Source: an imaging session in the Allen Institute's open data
# Somatostatin cells in visual cortex responded weakly in a mouse's first two minutes with new pictures

Less than two minutes into its task, a mouse was shown a photograph it had never seen. The picture flashed 24 times, and one inhibitory neuron in primary visual cortex hardly stirred until the last few. Another picture took over for ten seconds. Then the first came back, and from its first flash the same neuron responded about thirteen times as strongly as before. That picture remained the cell's favourite for the rest of the hour.

This was the sharpest case of a pattern shared by five neighbouring somatostatin (Sst) interneurons: they responded weakly while eight new pictures were being introduced, and they came on within minutes. Two more Sst cells barely answered the pictures all hour, then responded vigorously to a film. In this patch of cortex, Sst activity depended heavily on what was shown, on how alert the mouse was and on whether the task had only just begun. Novelty is a plausible cause of that slow start, though not the only one.

## The circuit and the experiment

Other work has established the basic wiring. Sst cells in the upper cortical layers collect excitation from surrounding pyramidal neurons and send inhibition back, largely onto their dendrites. The synapses that excite them start weak and strengthen with repeated spikes, so Sst cells favour sustained activity. They are themselves inhibited by VIP interneurons, which can thereby lift inhibition from pyramidal cells.

Experience shifts this balance. VIP cells are driven by novel pictures and suppressed by familiar ones (Garrett and colleagues, 2020, PMC7043888). Sst cells in layer 4 become more active as a grating grows familiar over days (Hayden and colleagues, 2021, PMC8287992). The present session catches the first minutes of such an acquaintance.

Seven Sst cells, called A to G here, were imaged 31 times a second with the calcium indicator GCaMP6f. They lay 275 micrometres deep, at about the level of lower layer 2/3, in a four-month-old male mouse. The mouse had been trained to lick for water when a repeating picture changed, and this was its first day with a new set of eight. Each flash lasted 250 ms and was followed by 500 ms of grey. One picture typically repeated about 12 times, here called a run, and occasionally a flash was omitted. Five minutes of grey screen came before and after the hour, and ten showings of a 30-second film ended the session.

The first five changes, all in the first minute, came with free water. After that the mouse worked for less than half the hour. It caught 2 of 32 changes in the first seven minutes, 44 of 78 between minutes 7 and 31, and 2 of 168 afterwards.

Pictures are numbered in order of first appearance. A "response" is the percentage by which a cell is brighter than at rest just after a flash, allowing for the fading signal from the previous one. Stray light from the screen confirmed the timing to about one imaging frame, and response sizes were measured after that light had gone. All measurements below come from this one session.

## 1. Responses were weak while the pictures were being introduced

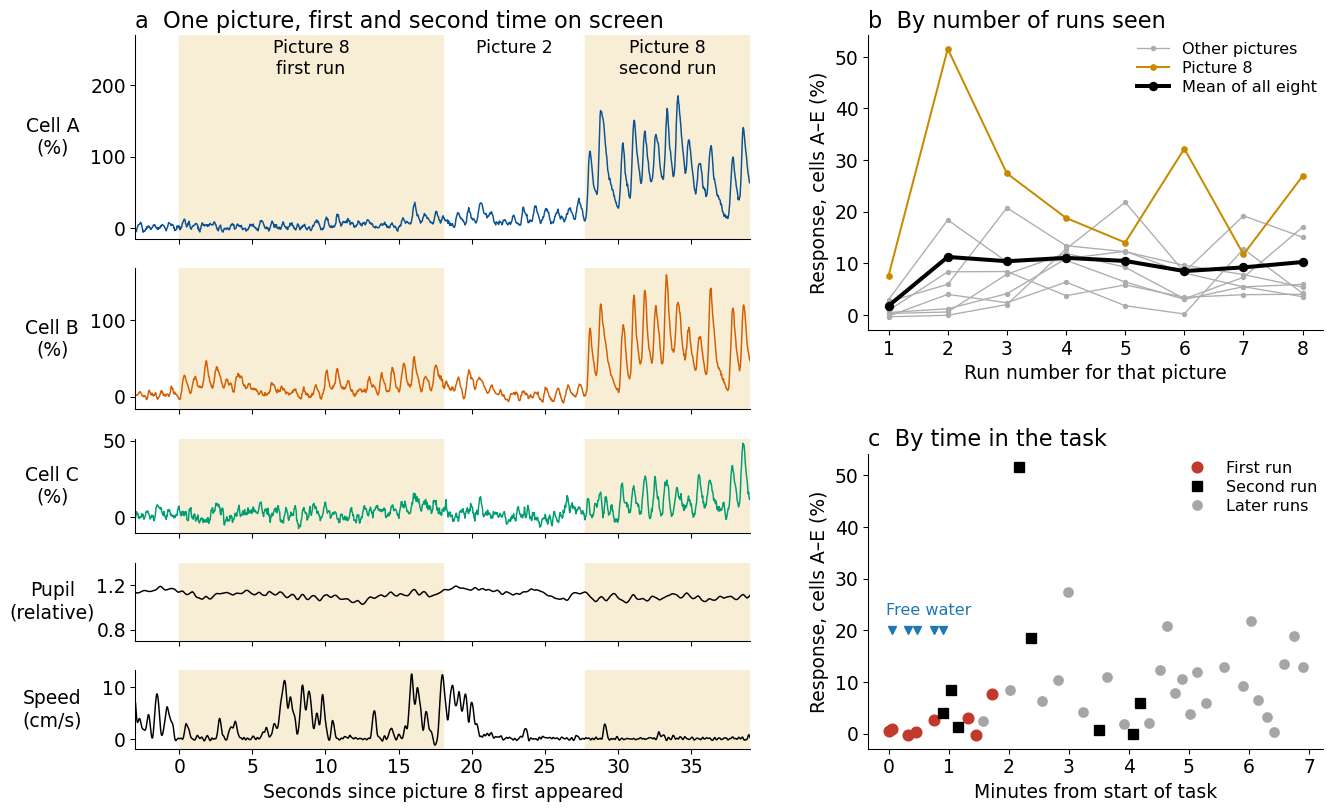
Across the eight pictures, cells A to E responded by 1.6% per flash during the first run, 10.9% during the second and 9.1% over runs three to ten (panel b). The second run exceeded the first for all eight pictures, but the typical picture reached only about 5%, and for three the gain was trivial and clear responses came only later. Each of the five cells increased. They were not all silent at first, since cell E gave about 14% to the debuts of pictures 5 and 6.

Picture 8 gave the largest step (panel a). Between its first and second runs, cell A went from 9% to 115%, cell B from 23% to 104% and cell C from 3% to 18%. The second run overshot, and cell A settled at about half that level. The pattern does not rest on this picture alone: the other seven averaged 0.8% in their first runs and 7.2% in runs three to ten.

The mouse was wide awake during the weak responses. Its pupil widened by 13% when the new pictures and free water began, and it ran much of the time. Running does not explain the weakness either, since flashes seen while running in the next few minutes evoked 11%. For picture 8, pupil diameter differed by under 2% between the two runs, and the eye and brain were in almost the same positions. On first-run flashes when the mouse stood still, cell A gave only 8%.

Whether the cells tracked each picture's novelty or a general early state is unresolved, because all the debuts fell in the first two minutes (panel c). Responses averaged about 1% in the first minute, 4% in the second and 18% in the third. Picture 2 was already effective on its return at 62 seconds, but picture 1 was still weak on its return just afterwards, and pictures 4 and 7 on theirs minutes later. Cell A's great step was also partly general: it gave 20% to the intervening picture 2, which usually evoked 2%. With no familiar pictures for comparison, novelty cannot be separated from the start of the task and its free water.

One candidate mechanism, given the published work, is that novelty drives VIP cells and they hold Sst cells down. Pyramidal dendrites would then be briefly freed from inhibition just when there is something to learn. No VIP cells were recorded, so this is a guess. The session does show that the opening weakness lasted only minutes, and that an average over the first day with new pictures would miss it.

## 2. A film drove the cells far harder than the pictures did

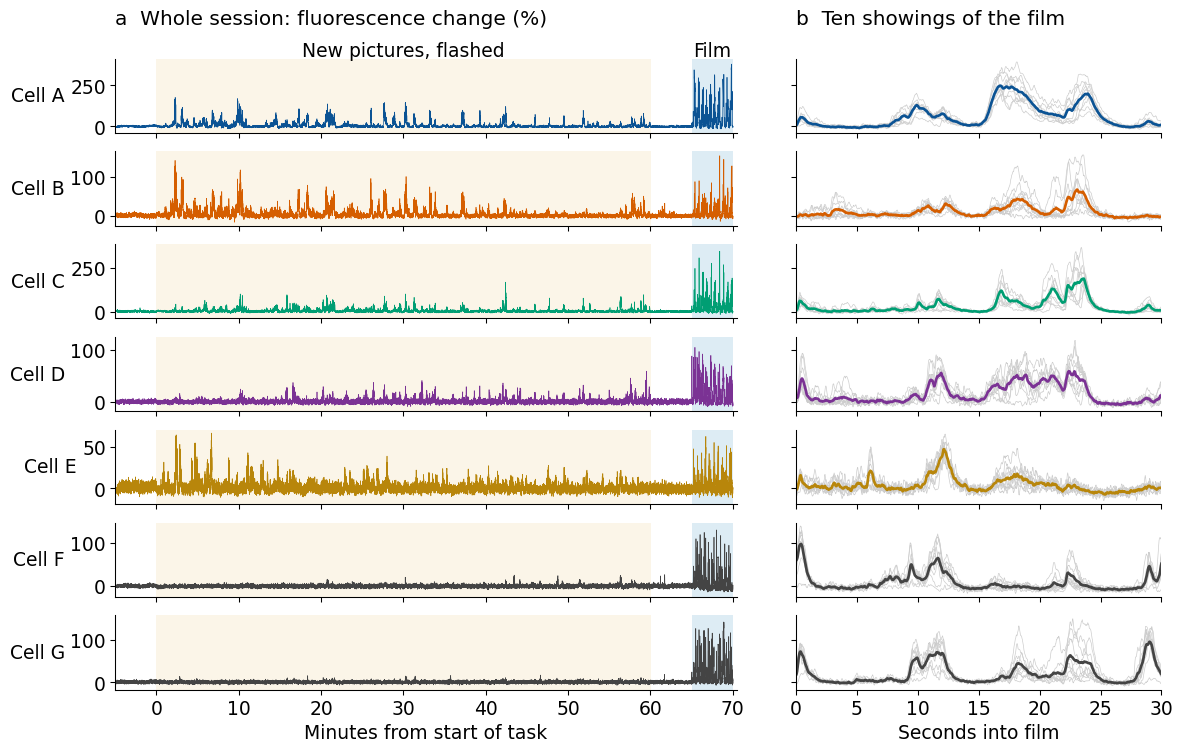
The seven cells averaged 0.2% above rest on the grey screen, 2.6% during the task and 22% during the film. Every cell followed the film reproducibly. Single showings correlated with one another at 0.52 to 0.85, whereas randomly time-shifted showings never exceeded 0.26.

Cells F and G were the extreme cases. No picture evoked more than about 1% on average in either, which is close to the signal from the surrounding tissue. At their preferred moments in the film they brightened by 96% and 94%. Judged on the task alone, two of these seven cells would have looked almost unresponsive. In the other five, the film peak was 1.8 to 6.7 times the average peak for the best picture, although cells B and E matched it in their strongest picture runs.

The film aroused the mouse, but the gap survived when only motionless periods with similar pupil size were compared (21% against 3%). Slow drift does not explain it, because the last minutes of the task still averaged 2.6%. Longer stimulation probably accounts for some of it, since pictures filled only a third of the time. When the film cut back to its opening, cells F and G brightened by about 55% in the same interval used to measure a flash response. Yet when that opening first appeared out of grey, they gave only 4% and 17%, so what came before seems to matter.

Continuous motion may keep pyramidal cells firing long enough to strengthen their synapses onto Sst cells. The film also had different content and had probably been seen on earlier days, so motion, content and familiarity cannot be separated here.

## 3. Three cells shared one favourite picture

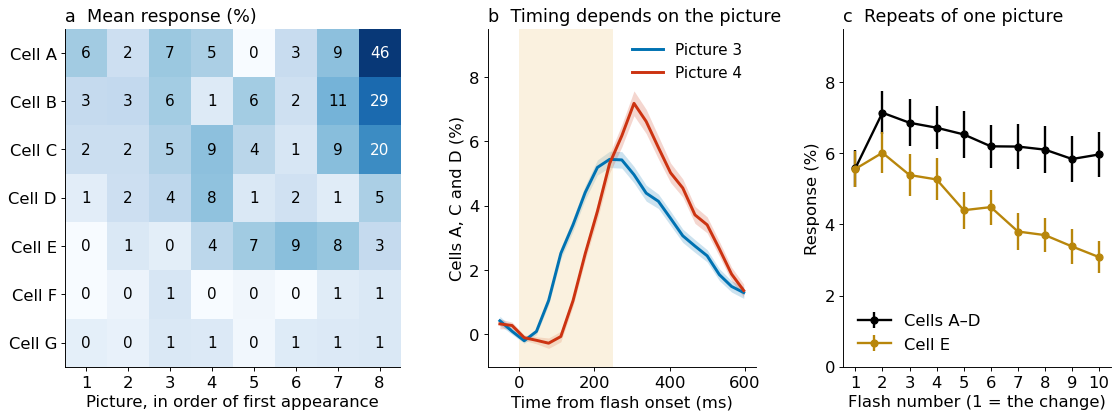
Cells A, B and C were well separated in the tissue, yet all preferred picture 8 (panel a). They gave it 46%, 29% and 20%, which was 2.4 to 5.3 times their next best response. Cell D preferred picture 4. Cell E averaged about the same for pictures 5, 6 and 7, but it favoured 5 and 6 early in the hour and 7 late. The average profiles repeated in interleaved halves of the data, with correlations above 0.96. They belonged to the cell bodies, since the surrounding tissue brightened by only about 4% at most.

As a result, the summed activity of these cells was very uneven. Picture 8 evoked 21% on average across the five responsive cells, and the other pictures evoked 2 to 7%.

In the film, the time courses of cells A to C correlated at 0.64 to 0.77, but cell D followed them just as closely despite its different favourite. Cells F and G formed a separate pair (0.68), and cell F was unrelated to cell A (0.00). The five responsive cells also fluctuated together from flash to flash, at 0.11 to 0.47, after allowing for picture, pupil, running and eye position.

Sst cells that pool from overlapping sets of pyramidal neurons would behave this way. Picture 8 may simply have placed strong contrast on the part of the visual field that this patch serves. The cells that depart from the shared preference suggest that neighbours do not all sample the same pool.

## 4. The picture set the timing more than the cell did

For picture 8, all five responsive cells reached half their peak between about 135 and 160 ms after onset. They came on almost together, within the span of one imaging frame.

Changing the picture moved the timing much further (panel b). In the clearest case, cells A, C and D reached half their peak at about 105 to 140 ms for picture 3, but at about 180 to 210 ms for picture 4. Each cell was 60 to 100 ms later for picture 4, and the pooled delay appeared in both halves of the session. Weak drive is not the explanation, because in cells C and D the later response was the larger one.

For some pictures, then, most of the calcium signal, which lags the spikes, develops only as the flash is ending. One possibility is that a picture which excites nearby pyramidal cells recruits Sst cells quickly, while one that acts through more distant cortex takes longer. Testing that would need receptive field maps, which this session lacks.

## 5. Changes and omissions brought no burst of activity

The change of picture is the event that earns water, but the Sst cells as a group gave it no emphasis. Their response to it was 0.96 times their response to the fifth through eighth flashes (95% interval 0.85 to 1.11).

The strongest flash was the second (panel c). Over 270 changes, the response rose from 5.3% on the first flash to 6.9% on the next. Cells A to D each showed this step, and their pooled step persisted when the mouse was sitting still and not licking. Cell E was the exception. It responded 35% more to the change than to the fifth through eighth flashes and faded steadily after the second. A mixture of strengthening and fading Sst cells has also been reported with gratings (Heintz and colleagues, 2022, PMC8873261).

When a flash was omitted, the cells simply fell back to rest. Only the tissue around cell E brightened, by about 2%, from an unknown source. The next flash evoked 5.5%, compared with 8.0% before the gap, and the one after had mostly recovered. The size of this drop depends on how much calcium signal lingers between flashes. It is under 20% if only the rise from the level just before each flash is counted.

Both effects fit a circuit in which a recent flash of the same picture primes the Sst response to the next. Strengthening input synapses could do this. So could a brief pulse of VIP inhibition after each interruption.

## 6. Visual responses shrank as the pupil narrowed

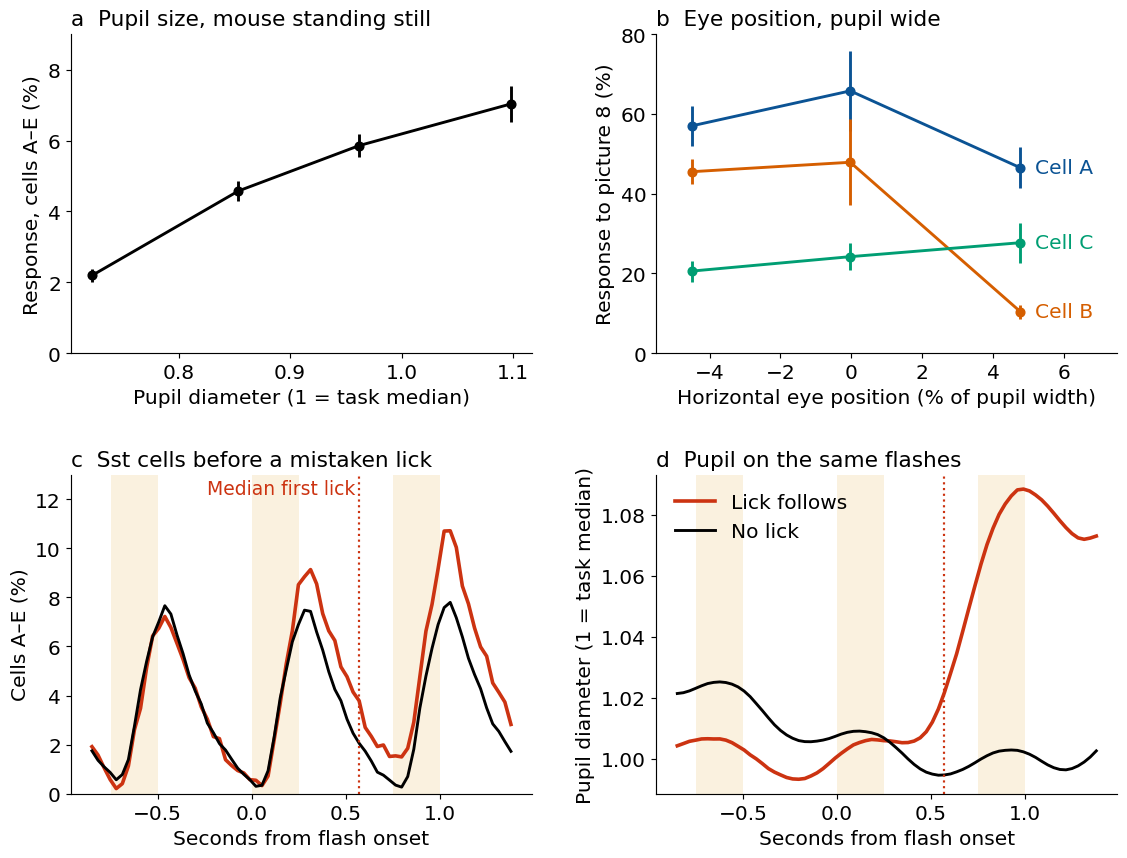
After the first runs, alertness went with stronger Sst responses. With the mouse standing still, cells A to E responded by 2.2% in the quarter of flashes with the narrowest pupil and by 7.0% in the quarter with the widest (panel a). All five changed in the same direction.

The course of the session agrees. Responses averaged 8.2% while the mouse worked and 3.4% between minutes 40 and 56, when it sat with a small pupil and never licked. In the last three and a half minutes it roused, and responses recovered to 5.2% although it earned no water.

Part of this slow decline may be optical. Five cells dimmed and two brightened over the session, as expected if the focal plane crept. Cell D brightened and its responses grew several-fold, so such trends cannot safely be called learning. The link to the pupil survived removal of slow trends, exceeding all 1,000 time-shifted comparisons, but it was then weak (correlation 0.11).

Movement alone did little. On the grey screen, running raised the cells by at most 2%. During work, flashes evoked about 11% when the mouse ran and 7% when it stood, though running also widened the pupil. Other work found that locomotion boosts Sst cells during visual stimulation but hardly in darkness; there, unlike here, a grey screen was enough (Pakan and colleagues, 2016, PMC5030095). Arousal probably amplifies the visual drive that pyramidal cells pass to them. That makes the opening weakness more notable, since it occurred with a wide pupil, a state that later accompanied large responses.

## 7. A small shift of the eye nearly switched one cell off

Cells A to C liked the same picture but differed in where the eye had to point (panel b). Among flashes of picture 8 seen with a wide pupil, cell B responded by 46% over most eye positions. It gave only 10% when the eye sat toward one side, a displacement of less than a tenth of the pupil's width. On the same flashes, cell A fell only from 60% to 46%, and cell C rose from 22% to 28%.

Pupil size was matched between the two positions. Cell B's dependence also held after allowing for running and elapsed time, and eye position predicted its responses on held-out runs better than pupil size did.

This bears on the previous finding, because the eye drifted toward that same side when the mouse sat quietly. Cell B's response to picture 8 dropped from 35% during work to 6% in the quiet spell and returned to 27% on rousing. Cell C's stayed between 21% and 23%. Some of what looks like an effect of arousal may therefore be the picture sliding across the retina. Presumably a feature of picture 8 lay near the edge of cell B's receptive field.

## 8. Activity rose slightly before a lick, as the movement began

While working, the mouse often licked at a picture that had not changed. On 108 such flashes, with the lick arriving after the response had been measured, cells A to E gave 7.9%. The same pictures without a lick gave 6.2% (p = 0.002; panel c). Cells B and C carried most of the difference.

The difference came late. The preceding flash was ordinary, and so was the first 220 ms of the response. The extra activity appeared about 300 ms before the typical lick, which came at 570 ms. The pupil then widened by about 9%, peaking well after the tongue had reached the spout (panel d).

This is weak evidence for any role in the decision. The extra activity separated lick from no-lick flashes only 61% of the time, where chance is 50%. On real changes, hits also tended to evoke more than misses, but with only about 70 trials the reliability of that gap depended on how the pictures were weighted. The brain also began to shift slightly at about 200 ms, so the mouse was already moving, and even cells F and G and the surrounding tissue brightened a little. Allowing for sideways brain motion left the effect intact, but motion in depth could not be measured. The most economical reading is that a signal accompanying the start of movement adds to a visual response already under way.

## What this suggests about Sst inhibition

These cells responded most to a continuous film, to particular pictures, to an immediate repeat and in an alert animal. They responded little in the first two minutes with new pictures, gave no collective emphasis to the rewarded change and were silent when an expected flash failed to come. If their calcium reflects the inhibition they deliver, pyramidal dendrites here are restrained most during continuing input and were left comparatively free as the task began. Seven cells in one mouse cannot establish that as a rule, or show that novelty was the cause. They do suggest a test: if novelty is what holds Sst cells back, a single new picture slipped in late in a session should evoke little activity on its first run and much more within the next few.

